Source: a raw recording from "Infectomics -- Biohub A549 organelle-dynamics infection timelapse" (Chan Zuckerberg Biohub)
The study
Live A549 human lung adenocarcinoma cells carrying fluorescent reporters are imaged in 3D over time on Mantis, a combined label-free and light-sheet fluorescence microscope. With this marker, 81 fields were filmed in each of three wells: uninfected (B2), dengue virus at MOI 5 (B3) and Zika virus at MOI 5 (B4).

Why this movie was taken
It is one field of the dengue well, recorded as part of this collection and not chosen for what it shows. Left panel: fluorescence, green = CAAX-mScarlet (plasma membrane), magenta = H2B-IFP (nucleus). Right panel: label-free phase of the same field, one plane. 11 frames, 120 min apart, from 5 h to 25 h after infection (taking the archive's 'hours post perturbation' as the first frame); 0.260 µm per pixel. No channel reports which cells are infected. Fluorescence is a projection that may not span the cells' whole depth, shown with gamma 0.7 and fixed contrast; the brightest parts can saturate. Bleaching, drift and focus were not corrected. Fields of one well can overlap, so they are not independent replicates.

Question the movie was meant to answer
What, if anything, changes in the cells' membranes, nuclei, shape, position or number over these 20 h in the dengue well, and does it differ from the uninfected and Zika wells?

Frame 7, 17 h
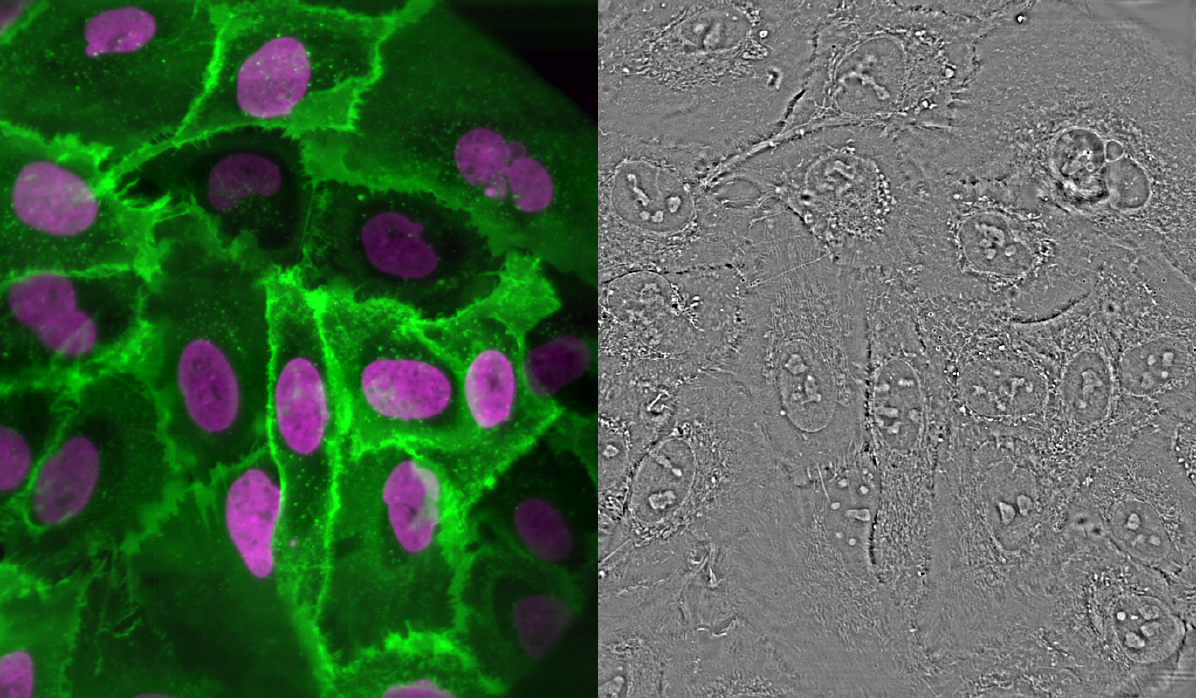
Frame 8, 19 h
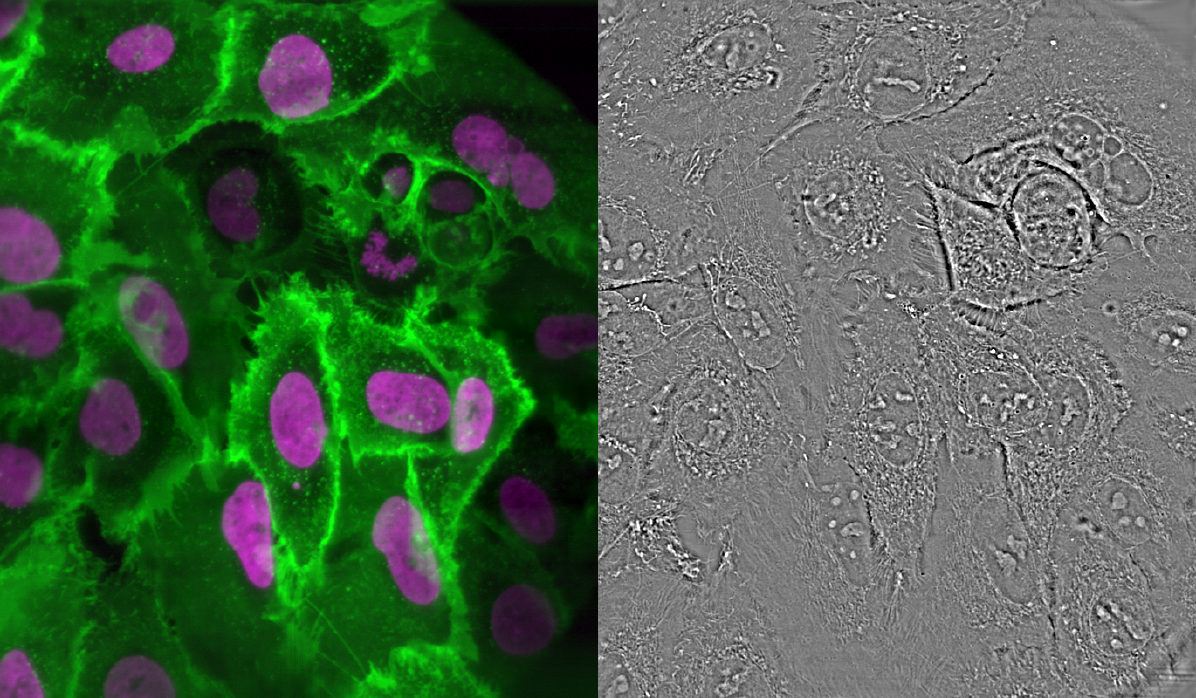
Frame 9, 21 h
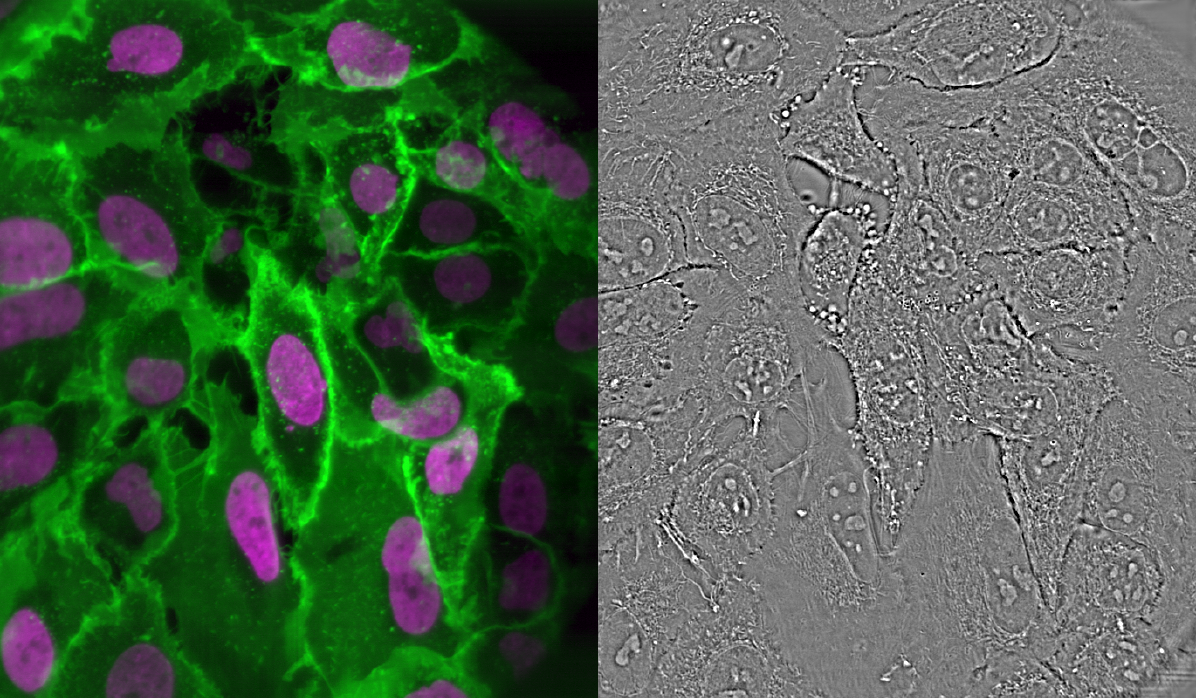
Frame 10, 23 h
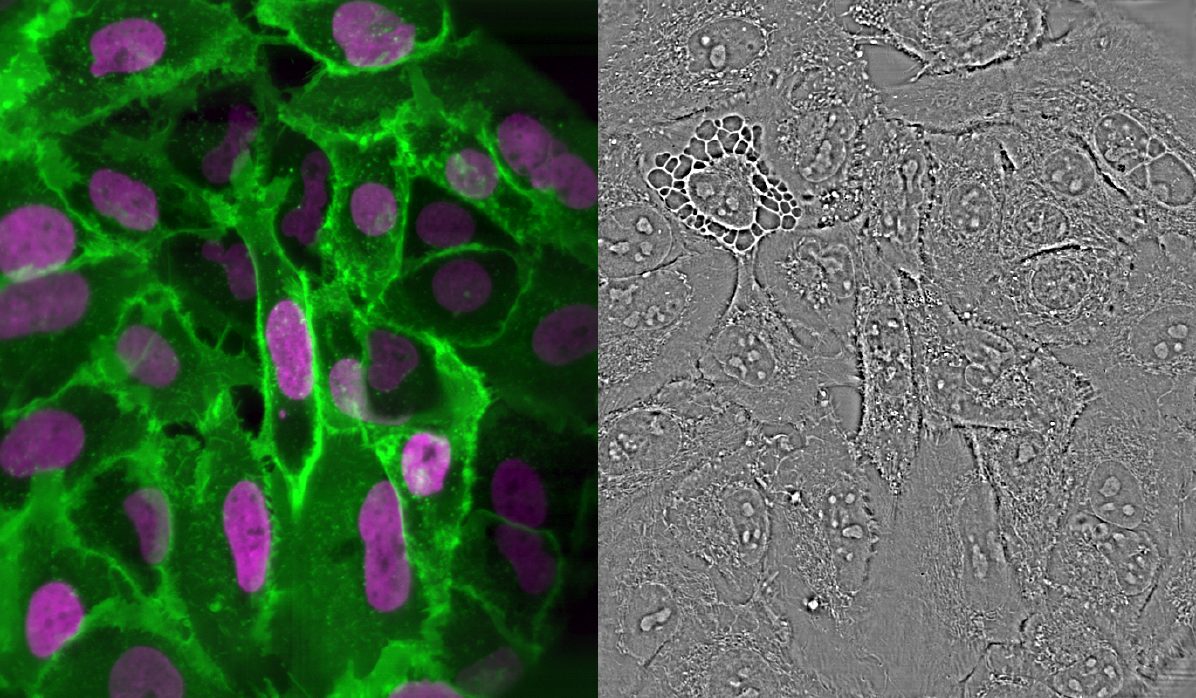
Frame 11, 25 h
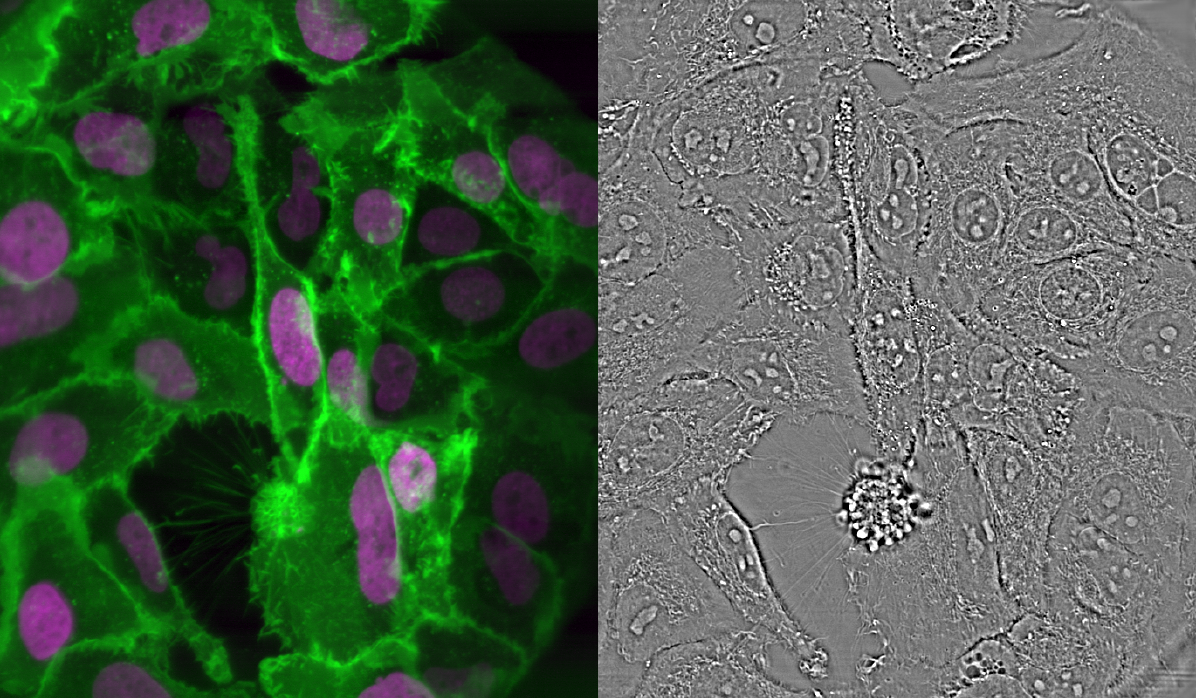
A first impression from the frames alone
Whole-cytoplasm vacuolation appears and clears within about 4 h, without chromatin condensation. The frames show granular cytoplasm at 21 h, a foam of tightly packed compartments around an indented, smaller nucleus at 23 h, and a cell without foam and with most of its nuclear area regained at 25 h. CAAX does not outline the foam. ER-derived vacuolation is reported as lethal in Zika-infected cells (see note 9), so a reversible form in a dengue well would be unusual. Inference: transient ER or endolysosomal swelling that squeezed the nucleus. Osmotic or light stress, or a brief macropinocytic burst, could also explain it, and the cell's infection status is unknown. A second vacuole cluster at 25 h suggests brief episodes that 2 h sampling would mostly miss.

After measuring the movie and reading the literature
A living cell foams up, then recovers
In a dengue-exposed culture, one lung cancer cell filled with dozens of fluid-looking bubbles around a shrunken nucleus at 23 hours, and two hours later, in the last frame, it was intact with its nucleus nearly back to size; what the bubbles are, and whether the virus had anything to do with them, cannot be told.

One cell, one episode. No organelle marker, fluid tracer, z-stack or infection stain exists, so what the compartments are and why they formed is untested.

At 23 h a spread A549 cell in the dengue well is a honeycomb: dozens of dark, smooth compartments with thin bright walls encircle the nucleus and a granular perinuclear mass. At 21 h its cytoplasm is finely filamentous, and at 25 h granular, without foam. An overlapping field recorded the same cell separately, with slightly changed compartment shapes, so a display, stitching or single-frame fault is excluded. The phase is one plane; foam out of focus at 25 h is unlikely but not excluded. A strict detector finds a cluster of 8 compartments in both foam frames and at most 3 in any other frame of six movies, though it misses small groups. Texture around the nucleus rises from 31.5 to 54.7 and falls to 33.9; around other nuclei it is 32-33.

The nucleus follows: half-maximum area 285, 187, 251 µm² at 21, 23, 25 h, and 293, 199, 265 in the overlapping field, while three neighbours change by -4, +9 and +21% from 21 to 23 h. Nuclear H2B brightens by 16-32% and returns; nucleoli stay visible, so this is mild compaction without pyknosis. Against this reading, integrated H2B falls 15-26% and is not fully regained, so part of the loss may be a change of depth in the projection. The neighbour map supports the same cell, intact at 25 h, the last frame. The first reader's observation stands, including a small vacuole cluster at the edge at 25 h, absent at 23 h.

Swollen endolysosomes or macropinosomes are my first choice, because that class reverses in hours in print. ER dilation, reported to lead to death with Zika, or a local osmotic or contractile event remain open: two neighbours contracted and re-spread just before, and two Zika cells show coarse pockets round a condensed mass, reduced two hours later in one.

No link to dengue is shown. It is 1 of about 90 nuclei at 23 h, none of four independent fields repeats it, and about 38 uninfected nuclei cannot show absence. Two-hour sampling would miss most such episodes.

The record has no paper. Transient vacuolation is established in print; the nearest case is BK polyomavirus in kidney cells. Ten searches of an open-access subset found no reversible form in flavivirus-exposed epithelial cells. What is left as new is one cell's rapid course. It is a well-recorded single case of a known kind, worth scoring across the 243 fields.

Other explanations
1. ER dilation, flavivirus or paraptosis-like (0.2). For: described for Zika with extensive vacuoles. Against: there it leads to death; no ER marker here.
2. Osmotic or contraction event with fluid pockets in or under the cell (0.25). For: two dim neighbours were contracted with CAAX-poor gaps at 21 h and re-spread by 23 h; Zika cells show coarse pockets round a condensed mass; the foam cell's nucleus also condenses. Against: a closed honeycomb inside a spread cell; three other neighbours' nuclei do not shrink at 23 h, so any such event was local.
3. Light stress: cannot be separated, as all wells are illuminated. Not seen in 2 uninfected fields, which is too few to exclude it.
4. Foam only out of the focal plane at 25 h (0.07): one plane only; but cytoplasm is in focus and nuclear area recovers too.
5. Different cell at 25 h (0.03): neighbour map and nucleoli argue against.
6. Display, stitching or reconstruction fault (under 0.02): two recordings, one with the cell in a different part of the field.
7. Dying, blebbing cell (under 0.03): such cells here are bright and rounded.

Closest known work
Nearest, PMC11581322 (opened): BK polyomavirus at very high dose causes transient endolysosomal vacuolation in a fraction of human kidney cells, from 3 h and mainly reversed by 36 h, with little impact on death. Same: virus-exposed culture, a fraction of cells, reversible. Differs: virus, cell type, hours to a day, markers and counts; HeLa and CV-1 did not vacuolate.
PMC5342458 (opened): review separating transient (weak bases, osmotic) from irreversible vacuolation; lists dengue and West Nile virus among vacuolating viruses and SV40 as having a transient form.
PMC10803372 (opened): drug-driven endolysosomal vacuolation, most cells normal within 8 h of washout.
PMC6971992 (opened) and PMC9555206 (opened): ER-derived vacuoles leading to paraptosis-like death in Zika-infected cells, citing Monel 2017 (not opened); no recovery in the passages read.
PMC8121593 (abstract only): dengue and vacuoles in blood monocytic phagocytes.
PMC9267113 (abstract only): drug-induced vacuolation in A549.
Left as new: only single-cell timing, under 4 h with nuclear compaction and recovery, in one dengue-exposed A549 cell of unknown infection status.

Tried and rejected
A first enclosed-hole detector found only 2-3 foam compartments, and ring filters fired on granules and blebbing dead cells; both discarded. The strict detector recovers the foam and ranks both its frames first but misses about half the foam compartments, most of the edge cluster and the coarse Zika pockets. The large rounded bodies by the giant cell were checked as vacuoles: they carry H2B, so they are nuclei and nuclear lobes. The median nuclear area falls from 305 to 194 µm² between 17 and 25 h, so nuclear shrinkage was judged in the tracked cell against three tracked neighbours. Neighbour outlines in the main field are cut by the edge or merge, so only the overlap field was used for that control. The dim neighbours' apparent nuclear collapse at 21 h was not used: threshold and depth confound it. My earlier statement that H2B intensity barely rises was corrected: the nuclear centre rises 16-32%.

